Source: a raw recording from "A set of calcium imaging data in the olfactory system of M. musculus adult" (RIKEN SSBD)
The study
Two-photon GCaMP imaging in living adult mice of olfactory sensory neurons and of mitral/tufted cell dendrites in olfactory bulb glomeruli, under controlled nasal airflow and odor presentation. Series vary airflow rate, odor, dilution, and periodic versus continuous airflow.

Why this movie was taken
It is one trial of a concentration series in a tracheotomized mouse, labelled benzaldehyde 1:2700 (odor and dilution inferred from the file label); a 1:300 trial is also listed. The indicator is GCaMP3 in the olfactory bulb, inferred to be in mitral/tufted dendrites in glomeruli. Artificial sniffing, one cycle per 0.6 s (inferred). Both panels show the same 501 x 24 µm strip, 0.66 µm per pixel. Top: fluorescence (gray). Bottom: dF/F against the mean of 48-53 s; black no change, red +30%, yellow +80%, white +150% or more, blue -25%, cyan -50%. 198 frames, 0.111 s apart, each the mean of 3 scans, cover 48.0-69.8 s of a 73 s recording. Odor time is not recorded; onset near 55 s is inferred from other sampled trials. No motion or bleaching correction; detector offset not subtracted; dF/F blurred (4 µm). No glomerulus is labelled.

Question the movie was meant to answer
Does fluorescence in the strip change during the odor trial, and if so where, when, in which direction, and with any relation to the sniff cycle?

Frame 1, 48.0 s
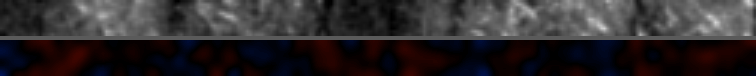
The strip most likely cuts across several olfactory bulb glomeruli, the neuropil balls where sensory axons from the nose contact mitral and tufted cell dendrites. Bright, streaky stretches roughly 80-140 µm wide alternate with dimmer gaps, as expected for GCaMP3-filled dendritic tufts separated by unlabelled periglomerular cells, glia or vessels, though no glomerulus boundary is marked.

In other work, sensory neurons expressing one odorant receptor type converge on one or a few glomeruli, so an odor drives a particular subset. Their glutamate depolarizes the tufts, calcium enters and GCaMP3 brightens. Periglomerular and other inhibitory interneurons can instead suppress tonic firing and lower calcium. Because the mouse is tracheotomized, nasal airflow is separated from breathing, and artificial sniffs (inferred at 0.6 s) can pace input, partly through mechanosensitive sensory neurons. GCaMP3's slow decay would blunt this rhythm. The trial asks which dendrites respond to dilute benzaldehyde, and in which direction.

For now the network appears to be at rest, before the inferred odor onset. The tufts show only faint, intermingled rises and dips against baseline, with no whole glomerulus standing out. Noise, slight movement or spontaneous, sniff-driven activity could each produce this; one frame cannot separate them. Resting brightness reflects indicator amount as well as calcium, so brighter tufts need not be more active.

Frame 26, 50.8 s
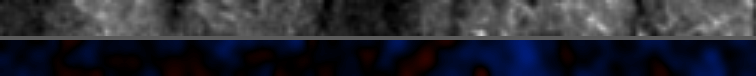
Before any odor is expected, tufts in one patch are already active, and half of them pulse at the artificial sniff rate. The patch is about 120 µm wide, lying between narrow dark gaps beyond the broad dim stretch. In the half nearer the dim stretch, calcium peaks near 48.7, 49.3, 49.9 and 50.5 s, at roughly 5-10% above baseline, and dips by up to about 15% between peaks.

That 0.6 s spacing matches the inferred airflow cycle, so airflow is probably exciting the sensory axons feeding these tufts. In other work, mitral and tufted cells lock to the sniff rhythm without odor [PMC7378796]. The dendrites hold their places, so sideways movement is an unlikely cause.

The other half behaves differently. It brightens alone at 49.7-49.8 s, by about 13% overall and nearly 20% at its strongest, while the near half is at or below baseline. Both are up at 49.9 s, and by 50.3 s both have slipped slightly below. This looks like a spontaneous burst in a second, adjoining glomerulus; external tufted cells, dendritic glutamate and gap junctions could synchronize it. Tufts beyond both gaps do not rise, which argues against a field-wide brightness change. Because this activity falls within the baseline window, weak dips need not mean inhibition.

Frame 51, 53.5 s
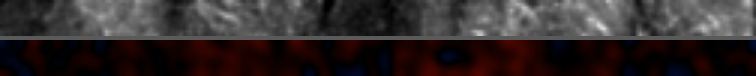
The two halves of the patch keep separate rhythms, so they are probably two adjoining glomeruli. The half nearer the broad dim stretch continues its fast cycle, rising by roughly 5-10% at 51.2 and 51.7 s, peaking more weakly near 52.3 and 52.9 s, and rising again at 53.5 s. Between these peaks it falls to about 10% below baseline. This spacing is again close to the 0.6 s airflow cycle, which makes sniff-paced input the likely drive before any odor.

Its neighbour does not follow that cycle. It sits about 5-9% low for most of 51.0-52.1 s, then stays 3-8% high from 52.3 to 52.9 s while the near half completes another trough. Opposite signs across a border that stays in place argue against a shared illumination change and suggest separate synchronized networks, each with its own sensory input. The neighbour's slower swings may be spontaneous.

The tufts across the dim stretch pulse weakly at the same 0.6 s spacing, most clearly at 51.7-51.9 s, when they reach about 10%. Common airflow drive could explain why they rise with the near half. All this precedes the inferred odor onset, so it sets the range that any odor response must exceed.

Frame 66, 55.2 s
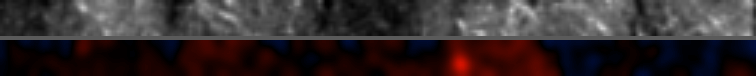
The near glomerulus, just beyond the broad dim stretch, continues its airflow-paced pulsing as the inferred odor onset approaches. It peaks at about 5-9% near 53.5, 54.1 and 55.2 s, with only a faint peak near 54.75 s, and its troughs reach about 12% below baseline at 55.0 s. Its neighbour stays flat or slightly low. Falls within 0.2-0.3 s are compatible with GCaMP3, whose half-decay after a spike train was about 0.19 s in cortical slices [PMC3465963], so they need no tissue movement.

At the near glomerulus's edge, beside the narrow gap, a structure about 10 µm wide brightens by up to roughly 20-25% at 55.2 s, more than the tufts around it. It could be a juxtaglomerular cell body or a dendrite of a bursting tufted cell; nearby landmarks hold still, though a shift in depth is not excluded. Its lead may mark the first odor-driven input, but one frame cannot show that.

The broad dim stretch brightens alone by about 10% at 54.8-54.9 s, so it probably contains weakly labelled or out-of-focus dendrites and is not merely an unlabelled gap. None of these rises clearly outlasts spontaneous activity.

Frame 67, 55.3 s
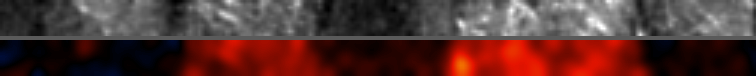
Benzaldehyde has probably begun to drive a subset of glomeruli. Within one 0.11 s step, three groups of dendrites gain calcium almost together. Averaged over each group, the tufts across the broad dim stretch rise from about 3% to 17%, the near glomerulus from about 9% to 28%, and its neighbour from baseline to about 22%. Raw fluorescence brightens too, with the dendritic pattern holding its place.

The rise stops at the narrow gaps, and the outermost tufts on both sides stay near baseline. This selectivity argues against a shared illumination change and fits glomerulus-specific receptor input, with glutamate from sensory axons depolarizing the tufts. The dim stretch gains only weakly, perhaps from sparse or out-of-focus dendrites. The small structure at the near glomerulus's edge is the brightest site, at roughly 45%, consistent with a strongly active cell or dendrite.

The neighbour's joining in does not undo the two-glomerulus reading, since both could receive input. The near glomerulus's rise comes when its next airflow-paced peak is due, but it is more than twice any earlier peak. The neighbour and the tufts across the dim stretch also exceed their earlier range. One frame cannot exclude a large sniff-driven burst; persistence would decide.

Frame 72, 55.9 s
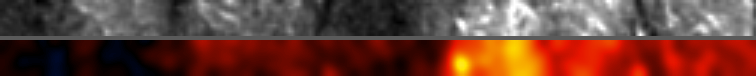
The responding glomeruli now peak in sequence, which strengthens the two-glomerulus reading. The tufts across the broad dim stretch reach about 35% at 55.4-55.5 s and fall to about 13% by 55.9 s. The neighbour peaks at 55.5 s, at about 55% overall and 75% at its strongest, then drops to about 30%. Meanwhile the near glomerulus sags to about 20% at 55.6 s and surges again to nearly 60% at 55.9 s. The dendritic pattern holds its place, so movement alone is unlikely.

The tufts past the far gap, flat until 55.6 s, climb to about 20% by 55.9 s, so their earlier quiet was delay, not lack of response. The opposite outermost tufts remain near baseline.

In other work, glomeruli respond to one odor with different latencies and sniff phases, reflecting receptor affinity, odor access and local inhibition; that is probably happening here. The near glomerulus's two surges keep the 0.6 s spacing it already had before the odor, so the odor appears to enlarge an airflow-paced response in place of starting a new rhythm.

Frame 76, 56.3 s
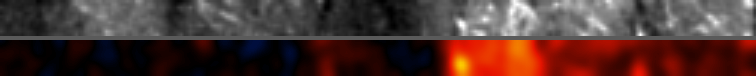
The near glomerulus now holds its calcium response while the others let go, so the odor drive is probably strongest or most sustained there. Its dendrites peak near 56.0 s, at roughly 63% overall and about 70% along the border with the neighbour, and remain at about 40% at 56.2-56.3 s. They have stayed above baseline for about a second, longer than any earlier spontaneous rise. The small structure at its edge remains among the brightest sites.

The tufts past the far gap fall from about 22% at 55.9 s to 10% by 56.3 s. The neighbour holds near 25% until 56.2 s, drops to about 15% at 56.3 s, and exposes the sharp border between the two glomeruli. Across the dim stretch, the tufts return to baseline.

Weaker receptor input between sniffs, perhaps with interneuron inhibition, could produce these falls. The neighbour loses about a third of its signal in 0.11 s, which GCaMP3 can follow if input simply stops, given its half-decay of about 0.19 s in cortical slices [PMC3465963]. The near glomerulus's peak and trough fall where its earlier 0.6 s rhythm predicts, so sniff-paced excitation probably rides on the sustained drive.

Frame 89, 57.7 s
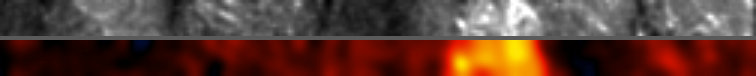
The near glomerulus now keeps a sustained calcium plateau with a sniff rhythm on top, so its tufts are probably being re-excited with each airflow cycle before calcium clears. It peaks near 56.5, 57.1 and 57.7 s, at about 60-70% overall and 70-80% along the neighbour's border, and never falls below about 35-40% between. With the surges at 55.4 and 56.0 s, this makes five odor-period rises about 0.6 s apart, in step with the weaker rhythm seen before onset. The swing is now more than twice as large, so odor and airflow probably combine on the same sensory input.

The neighbour instead drops almost to baseline by about 56.6-56.8 s and then stays within about 10%, with no clear 0.6 s rhythm. Its brief response probably reflects receptor adaptation or interneuron inhibition; its local dips are too small to establish suppression.

The tufts past the far gap keep a rhythm of about 5-20%, in phase with the near glomerulus. Shared airflow drive fits. Sideways movement is too small to explain it, since dendrites hold their places and the neighbour lying between the two groups does not ripple. The dim stretch has also risen to about 10-14%, pulsing in the same rhythm, a weak but lasting gain. Tufts across it stay near their spontaneous range.

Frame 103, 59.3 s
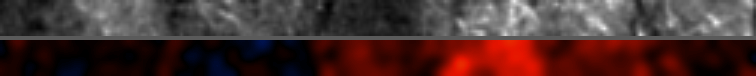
The near glomerulus is slowly losing its calcium plateau while its rhythm continues, so calcium now clears further between airflow cycles. Its peaks ease only from about 61% at 57.7 s to 55% at 58.3 s and 51% at 59.0 s, while the troughs deepen from about 35% at 57.4 s to 31%, 26% and then 25% at 59.3 s. The low at 59.3 s is therefore one more trough and not a collapse. The small structure at its edge declines in parallel, as if sharing the same input.

Receptor adaptation, weaker transmitter release or growing interneuron inhibition could cause this slow decline. In other work, weaker glomerular responses after prolonged odor trace mainly to the sensory neurons [PMC4585128], though with much longer exposure than this. Bleaching is unlikely because the other tufts do not decline similarly.

The neighbour rises from baseline at 58.5 s to about 17% at 59.0 s, then eases to about 11% at 59.3 s. Relief from inhibition is possible, but this barely exceeds its spontaneous range. The tufts past the far gap still pulse at about 5-15%. The dim stretch holds a weak gain of about 8-18% with the same rhythm, while the tufts across it rise to about 14% at 57.8-58.0 s, then settle around baseline.

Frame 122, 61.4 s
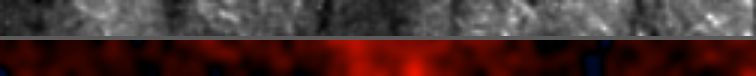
The near glomerulus has now returned nearly to baseline because an expected airflow-paced surge has failed, so its odor drive has probably ended. Its tufts still surge to about 49% at 59.5 s, 43% at 60.2 s and 46% at 60.7 s, keeping the 0.6 s spacing, with troughs of about 20%. The next surge was due near 61.3 s. Instead calcium stays near 20% at 61.1-61.2 s and drains to about 8% by 61.4 s, and the edge structure falls with it.

Odor ending, about 6 s after the response began, is the likelier cause, since adaptation would be expected to shrink the surges gradually and these were still large. The 1:300 trial of the same strip also begins its steady fall just after 61 s, which fits a shared end of odor delivery, although its time is not recorded. Loss of more than half the signal over about 0.3 s is compatible with GCaMP3 decay.

The dim stretch rises from about 8% to 17% as the near glomerulus empties, so its signal is not simply spillover; sparse or out-of-focus dendrites with their own input could explain it. The neighbour shows a small rise of about 13% at 61.1 s and stays within its spontaneous range.

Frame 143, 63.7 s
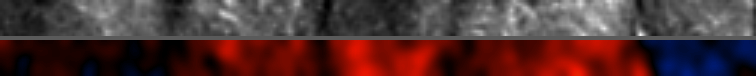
The near glomerulus has lost its odor-evoked calcium plateau and passes through an undershoot before its airflow rhythm returns. Its tufts fall below baseline from 61.6 s, to about -8% overall and -13% along the neighbour's border at 62.2 s, with hardly any rhythm. Small peaks then return at 62.6, 63.2 and 63.7 s, reaching 4-11%, on the same 0.6 s schedule as before.

This undershoot, confined by that border, could reflect lingering interneuron inhibition, a pause after strong firing or lost tonic input. In the 1:300 trial of the same strip, the same glomerulus undershoots more deeply and for longer, by about 20%, and its rhythm nearly vanishes while the tufts across the dim stretch keep theirs. That favours a real pause in firing over movement or a depth shift.

The neighbour bursts twice, to about 13% at 61.9-62.0 s and 19% at 63.7 s, its largest rise since its early response. Release from inhibition is possible, and neither burst follows the 0.6 s cycle clearly.

The tufts past the far gap sink gradually to about 6% below baseline, through mild suppression or a local depth shift. The dim stretch remains about 10-20% above, touching 28% at 62.1 s.

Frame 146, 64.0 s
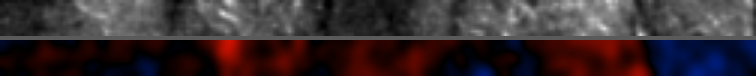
Activity that had risen together in several dendrite groups is now subsiding, so the neighbour's rise at 63.7 s was probably a brief burst and not a renewed odor response. The neighbour falls from about 19% to 9% within 0.3-0.4 s, while the near glomerulus slips from 10% to baseline, where its 0.6 s rhythm places a trough. Because both fall together, shared sniff-driven input ebbing between airflow cycles is a simpler explanation than release from inhibition in the neighbour alone. The speed of the falls is compatible with GCaMP3 decay.

The dim stretch drops too, from about 20% to 6%. Slow depth drift therefore cannot explain all of its elevation. The tufts across it stay near 12% until 64.0 s, then start to weaken, though their streaky dendrites stay brighter than the rest, perhaps because a few cells there remain active.

The tufts past the far gap hold at about 6-8% below baseline, which argues against a field-wide brightness change. Their steady deficit still fits lasting suppression or a local depth offset.

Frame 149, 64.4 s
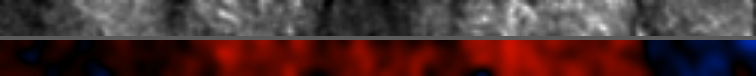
The near glomerulus is excited again by the next airflow cycle, a modest sniff-driven burst and not a renewed odor plateau. Its tufts climb from around baseline at 64.0 s to about 13% at 64.3 s and 17% at 64.4 s, strongest at about 21% beside the neighbour's border, where a curved process also brightens in raw fluorescence while holding its place. The peak comes about 0.6 s after the one at 63.7 s and is larger, so the tufts are probably recovering from their undershoot.

The neighbour first dips to about 5% at 64.2 s, then recovers to 13%. Its rises at 63.7 and 64.4 s lie roughly one airflow cycle apart, but it has followed no steady 0.6 s rhythm before, so two peaks cannot show locking. The tufts across the dim stretch, and the dim stretch itself, strengthen with it to about 11-13%.

The outermost tufts beyond these groups stay near baseline, arguing against a uniform brightness change. The tufts past the far gap stay below baseline, but their deficit eases from about 7% to 4%. Shared airflow input to several glomeruli fits this.

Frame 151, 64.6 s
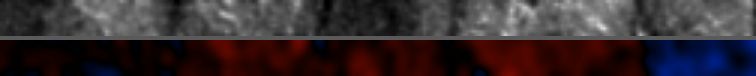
The burst at 64.4 s is already ending, so it was one more brief airflow-paced excitation and not the start of renewed odor drive. Along the neighbour's border, the near glomerulus loses calcium signal from about 21% to 15% and then 10% in 0.2 s, while its dendrites hold their positions. The neighbour falls from about 13% to 5% and the tufts across the dim stretch to about 6%, in parallel, and the dim stretch weakens more patchily.

The tufts past the far gap sink with them, from roughly 4% to 7% below baseline, so their slight easing at 64.4 s was part of the same ripple riding on a steady deficit. A shared sniff input that weakens between airflow cycles would fit, and this fall comes about 0.6 s after the one at 64.0 s. Losing half the signal in 0.2 s is what GCaMP3 allows when calcium entry simply stops, since its half-decay was about 0.19 s after spike trains in cortical slices [PMC3465963], so tissue movement need not contribute. The opposite outermost tufts barely change.

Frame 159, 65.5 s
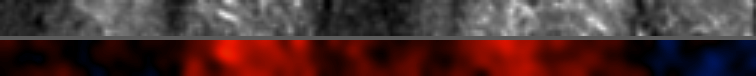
The tufts across the dim stretch now build up calcium over nearly a second, while the near glomerulus follows its faster rhythm, so the two groups are probably governed by partly separate circuits. The tufts climb from roughly 5% at 64.7 s to 18% by 65.5 s, and to about 23% around a cluster of streaky dendrites that stays in place. This is their strongest rise since the early response. Calcium from successive bursts may be summing, or external tufted cells may be firing in a prolonged late burst; a slow depth drift is not excluded.

The near glomerulus peaks at about 12% at 65.0 s, falls to around 3% at 65.2-65.3 s, and surges to 18% at 65.5 s, about 22% along the neighbour's border. With its rise at 64.4 s, this again fits airflow pacing. The tufts show only a shallow pause, near 65.3 s, so the shared input I invoked at 64.6 s cannot be their only drive. The neighbour rises only weakly, to about 9%, and the tufts past the far gap remain about 3-6% below baseline.

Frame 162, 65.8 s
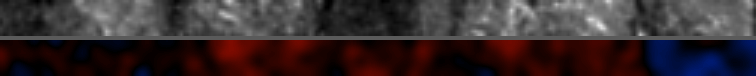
The near glomerulus ends another brief burst, and this time the tufts across the dim stretch decline with it, so a shared airflow input probably still reaches both. The near glomerulus peaks at about 20% at 65.6 s, and 25% along the neighbour's border. By 65.7 s its calcium signal holds mainly in those border dendrites, then drops to about 5% overall. These lows, near 64.0, 64.6, 65.2 and now 65.8 s, recur every 0.6 s and continue the pacing seen before and during the odor response.

The tufts stay at about 18% until 65.6 s, then fall to about 8%, while their streaky cluster dims in place. The partly separate circuits I proposed at 65.5 s are therefore less secure. Falls of this speed are compatible with GCaMP3 decay after a burst stops.

The neighbour and dim stretch change little, staying at roughly 5-9%, which argues against a uniform brightness change. The tufts past the far gap stay about 5% below baseline.

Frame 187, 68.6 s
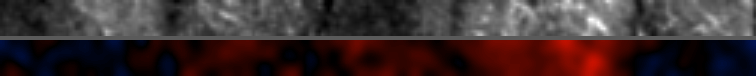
The near glomerulus keeps pulsing with the airflow cycle while the neighbour goes quiet and then bursts, so the two circuits still work independently about 13 s after the first response. The near tufts peak near 66.2, 66.8, 67.4, 67.9 and 68.6 s, at about 10-16%, and return to around baseline between. The tufts across the dim stretch pulse with them at first, strongly at 66.2 and 66.8 s (about 13-16%), then more weakly.

The neighbour sinks slowly. It falls from about 6% to just below baseline at 66.3 s, stays there until 67.3 s, and reaches about -9% by 68.1 s. At 67.9 s it is dim while the near glomerulus is at its peak, with a sharp border between them. It then jumps to about 15% overall by 68.6 s, and more in a streaky dendrite near the far gap, which brightens in place and makes movement alone less likely. Removal of inhibition, rebound firing of external tufted cells or a spontaneous burst could each explain this; one rise cannot tell whether it will last.

The near and neighbour glomeruli are both low at 68.2-68.3 s. The tufts past the far gap stay about 5-9% below baseline, then approach it briefly at 68.6 s.

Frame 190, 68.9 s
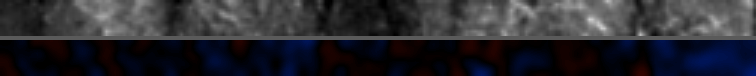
The burst across the middle glomeruli collapses within about 0.3 s, so the neighbour's jump at 68.6 s was brief excitation and not renewed odor drive. The tufts across the dim stretch lose their small rise first, by 68.7 s, and the near glomerulus falls from about 12% to baseline by 68.8 s. The neighbour holds longest, stepping from about 15% to 9%, then 5%, and reaching baseline by 68.9 s, while its streaky dendrite dims in place. Its tufts probably start from a larger calcium load, and this pace is close to GCaMP3's own decay, so a sudden end of firing could explain it without movement.

Extending the 0.6 s series of lows seen from 64.0 to 65.8 s predicts troughs near 68.2 and 68.8 s, and the near glomerulus is lowest at 68.2-68.3 and 68.8-68.9 s. The rhythm has therefore kept its timing across many cycles, as an external airflow clock would impose.

The tufts past the far gap sink again to about 5% below baseline, so their easing at 68.6 s was probably one ripple on a lasting deficit; a local depth offset remains possible.

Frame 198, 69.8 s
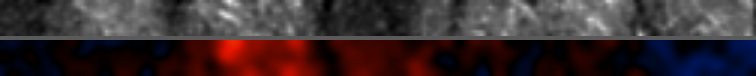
The tufts across the dim stretch fire two late bursts that the other glomeruli join only weakly, so common airflow drive is probably amplified by that group's own network. Their calcium signal rises from around baseline to roughly 14% at 69.2-69.3 s, falls to about 3% at 69.5 s, and returns to about 15% by 69.7-69.8 s. The streaky dendrites lead, reaching about 20% while holding their places.

The near glomerulus gains only about 6% at 69.2 s and 69.7 s, and the neighbour about 8% at 69.3 s. The near glomerulus's low at 69.5 s continues the 0.6 s rhythm, and the tufts' bursts share that spacing, so the slow, separate circuit suggested at 65.5 s cannot describe these tufts generally. Falls this fast are within GCaMP3's range, and a depth shift is unlikely to pick out one group each cycle.

The tufts past the far gap stay about 5-7% below baseline. As the trial ends, only the near glomerulus has shown a strong, sustained odor-like plateau; these late bursts most likely reflect airflow-paced activity of the kind present before the odor.

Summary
Sensory axons carrying one receptor type converge on a glomerulus and excite mitral and tufted cell dendrites, whose calcium GCaMP3 reports; interneurons can suppress them. Before the inferred odor onset (48-55 s), the near glomerulus already pulsed every 0.6 s, by about 5-10% around baseline, as did the tufts across the dim stretch more weakly. The adjoining neighbour instead made slower, independent swings, so the two are probably separate glomeruli. At 55.3 s, three groups brightened almost together: the tufts across the dim stretch (peak about 35%), the neighbour (about 55% at 55.5 s) and the near glomerulus; the tufts past the far gap followed at 55.8-55.9 s. Most strong responses were brief. The near glomerulus alone held a large plateau, with peaks of 60-70% and troughs of 35-40% at first, probably because each airflow cycle re-excited it before calcium cleared. Its troughs then deepened to about 20%, but it still surged to 45% at 60.7 s. The surge due near 61.3 s failed, calcium drained, and the glomerulus dipped below baseline until about 62.4 s. Its small airflow-paced pulses then resumed. The dim stretch kept a weaker gain of about 10-20% until about 64 s. The tufts past the far gap drifted to about 5-8% below baseline.

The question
Mostly answered. Fluorescence clearly changes: selected dendrite groups rise from 55.3 s, and the 55.9 s frame shows the near glomerulus strongest while the outermost tufts on the opposite side stay near baseline. The sustained rise ends by 61.4 s. Decreases are weaker: the near glomerulus at 61.6-62.4 s and the tufts past the far gap afterwards. A 0.6 s rhythm runs through most of the trial in the near glomerulus with nearly constant timing, before, during and after the odor response, fading only in the undershoot. It more than doubles in size during the odor and is not distinct in the neighbour. Dendrites shift sideways by only about 0.1-0.2 µm, and the falls are no faster than GCaMP3 allows, so airflow-paced neural activity is much likelier than movement. The 1:300 trial of the same strip responds at the same time, more strongly, in the same groups, and also falls just after 61 s, which supports benzaldehyde as the cause. Sniff and odor times were not recorded, and no clean-air trial was compared.

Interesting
1. Adjoining glomeruli differ in both rhythm and duration: the near one is sniff-paced and sustained, the neighbour is barely paced and nearly quiet by 56.7 s. At 1:300 the neighbour again responds strongly but briefly. The difference is clear; its cause, adaptation or local inhibition, is a guess. Image sensory axon terminals alongside dendrites, and block GABA receptors locally.

2. After the odor, the near glomerulus undershoots slightly here. At 1:300 it falls about 20% below baseline for several seconds, and its rhythm nearly vanishes while the tufts across the dim stretch keep pulsing. A pause in firing that grows with the preceding response fits well; whether inhibition or the cells' own recovery causes it is open. Record membrane potential in tufted cells after odor ends.

3. Late bursts (63.7, 65.5, 68.6 and 69.8 s) reach about 15-20%. Those in the near glomerulus and the tufts across the dim stretch keep the airflow spacing, whereas the neighbour's do not, so they probably have different drives. Compare clean-air and no-airflow trials with recorded sniff phase.

4. The tufts past the far gap stay slightly below baseline from about 62.5 s. At 1:300 they stay slightly above instead, so suppression caused by the odor is doubtful, and a slow local depth shift or change in tonic activity fits as well. A calcium-insensitive reference fluorophore would separate them.

